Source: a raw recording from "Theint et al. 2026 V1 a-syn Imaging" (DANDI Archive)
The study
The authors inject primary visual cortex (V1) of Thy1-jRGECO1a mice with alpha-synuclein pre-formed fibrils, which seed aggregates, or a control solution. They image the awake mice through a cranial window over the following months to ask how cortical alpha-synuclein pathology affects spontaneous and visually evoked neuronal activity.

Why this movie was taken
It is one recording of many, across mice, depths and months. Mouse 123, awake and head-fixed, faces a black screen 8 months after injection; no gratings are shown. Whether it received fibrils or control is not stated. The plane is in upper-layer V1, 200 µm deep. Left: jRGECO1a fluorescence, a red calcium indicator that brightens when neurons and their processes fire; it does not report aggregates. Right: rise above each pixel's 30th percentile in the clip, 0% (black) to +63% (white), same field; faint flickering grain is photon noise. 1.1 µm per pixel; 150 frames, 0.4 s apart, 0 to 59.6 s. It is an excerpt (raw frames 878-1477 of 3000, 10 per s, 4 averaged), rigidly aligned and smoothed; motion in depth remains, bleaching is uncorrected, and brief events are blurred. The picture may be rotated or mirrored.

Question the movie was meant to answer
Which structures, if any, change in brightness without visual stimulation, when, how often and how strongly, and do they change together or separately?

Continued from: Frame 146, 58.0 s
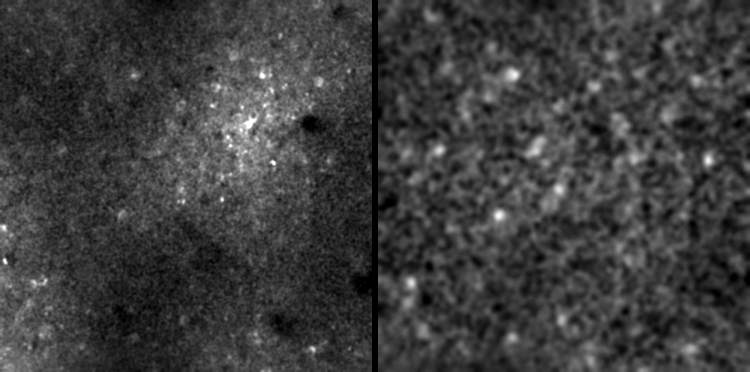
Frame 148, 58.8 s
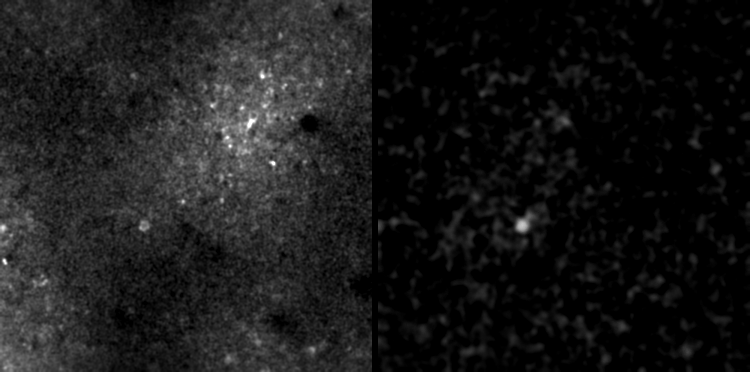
The shared episode ends, and one neuron becomes the main signal as the cortex falls quiet. The neuropil drops sharply by 58.4 s and is at or below baseline almost everywhere by 58.8 s. The punctum outside the bright neuropil lasts as a weaker rise through 58.4 s, so it probably kept firing a little longer, while the lower-fringe structure that led with it is already lost. Most of the late spots from 58.0 s have also gone, and the few rises at 58.4 s do not last, so neither group shows sustained firing.

At 58.8 s a soma-sized, faintly ring-like profile stands out, with a dimmer extension that may be a process. It is not the structure that has just faded but the lower-fringe neuron active at 20.4, 33.6, 43.6 and 55.2 s, in the same place and with the same outline. The ring fits cytosolic jRGECO1a around a nucleus, and brightening by nearly half against a falling neuropil suggests a burst of its own, perhaps from local input. It is not distinct at 58.4 s, so the onset is abrupt, and only a couple of sharp puncta dim as it appears. Movement into focus is therefore a weaker explanation, though not excluded.

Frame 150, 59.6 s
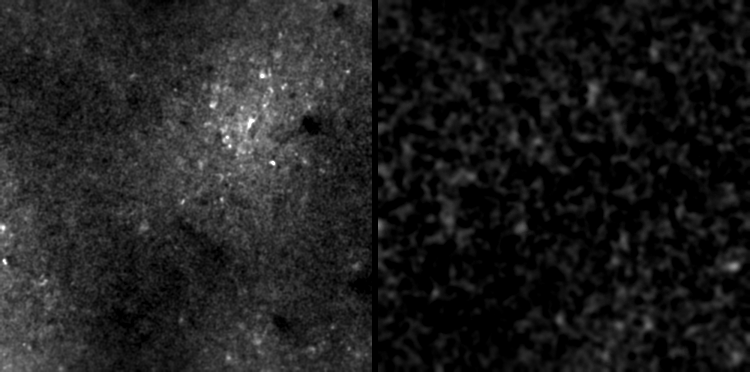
The lower-fringe neuron is switching off in steps while the cortex passes through a deep trough and starts a weak, patchy recovery. At 59.2 s the neuropil is far below baseline, yet the neuron remains the clearest signal, almost as strong relative to its surroundings as at 58.8 s though without its extension. By 59.6 s it has fallen to about half, only a trace in the recovering neuropil. A signal held for two samples outlasts what calcium extrusion alone would give in Thy1-jRGECO1a neurons, so the cell probably kept firing to about 59.2 s and then stopped. Its independence from the diffuse signal makes movement into focus unlikely as the whole explanation.

By 59.6 s a structure near the side edge is weakly raised. It matches the one beside the edge vessel that brightened at 2.8, 14.4, 28.8 and 54.8 s, so it is probably another repeatedly active neuron or process starting to respond. Few sharp puncta change as the diffuse signal returns, so depth movement is not needed to explain either event.

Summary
In awake V1, firing admits calcium, which brightens jRGECO1a until it is pumped out. Without gratings, recurrent, long-range and arousal-related inputs are the likely drivers. The neuropil rose across the field by 10 to 27% nineteen times, at 1.2, 3.6, 6.4, 8.8, 12.4, 14.4, 16.0, 17.2, 18.8, 20.4, 25.2, 27.6, 34.4, 36.0, 38.0, 50.8, 53.2, 56.0 and 58.0 s. Peaks were 1.2 to 12.8 s apart, typically about 2.4 s, and the longest lull ran from 38.4 to 49.6 s. Many rises ended within 0.4 to 0.8 s. In Thy1-jRGECO1a V1 half the signal clears in 0.11 to 0.18 s (PMC6181368), so such falls need not mean motion.

Individual structures behaved more independently. An edge pair outlasted the 6.4 s episode, and a central pair stayed raised at 26.0 s. One soma-sized lower-fringe neuron brightened repeatedly at 0.4–0.8, 20.0–20.8, 32.8–35.2, 37.6–38.4, 40.4–46.0, 54.8–55.2 and 58.8–59.6 s. A ring-shaped soma peaked at 51.2 s as the neuropil fell. During the lull, several sites bright at 0.0 to 1.2 s became active again at 40.4 to 43.2 s.

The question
The movie answers most of it. Soma-sized profiles, compact processes and diffuse neuropil all changed without visual stimulation. Local rises usually lasted one to a few frames, sometimes two seconds or more, and the strongest reached the top of the +63% scale; neuropil rises were smaller. The neuropil rose together about every two to three seconds, with long gaps. Discrete structures were partly shared with it (25.2, 38.0, 50.8 s) and partly separate (32.8, 41–45, 47.6, 51.2, 58.8–59.2 s); many bright puncta never clearly rose.

Separate events against low neuropil are the clearest evidence of firing. For the diffuse rises, typical sharp puncta gained only about 2% while the field gained 19%, so neither a change in illumination nor strong defocus explains them. A few puncta did dim (about 3 of 86, against fewer than 1 in quiet frames), so small movements occurred and some single-frame spots are insecure. No behaviour was recorded, so the driver is unknown. Treatment and aggregates are unknown too, so nothing here bears on pathology.

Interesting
1. One lower-fringe neuron is repeatedly active, in at least seven bouts within 60 s, several starting or continuing while the neuropil is low. It could be strongly connected or hyperexcitable. Confidence is high that the same site brightens repeatedly, moderate to high that this is firing, and low for its cause. Fast volumetric imaging, then targeted patch recording, would test this.

2. A group of sites active at 0.0–1.2 s is active again at 40.4–43.2 s, more alike than the opening is to any other time. It may be a recurring ensemble, as known in mouse V1 (PMC8376248), but the fine texture between the sites also matches somewhat better, so a shared focal depth may help reveal them. Confidence is high for the recurrence and low to moderate for an ensemble. Volumetric imaging with a calcium-independent fluorophore would separate these.

3. Several sharp puncta stay bright throughout without matching rises. They may be lysosomes holding indicator, as shown for jRGECO1a (PMC4846379), or quiet processes. Confidence is moderate to high that they are not strongly active and low on identity. Lysosomal co-labelling (LAMP1) would test this, and phospho-synuclein staining would show any link to aggregates.

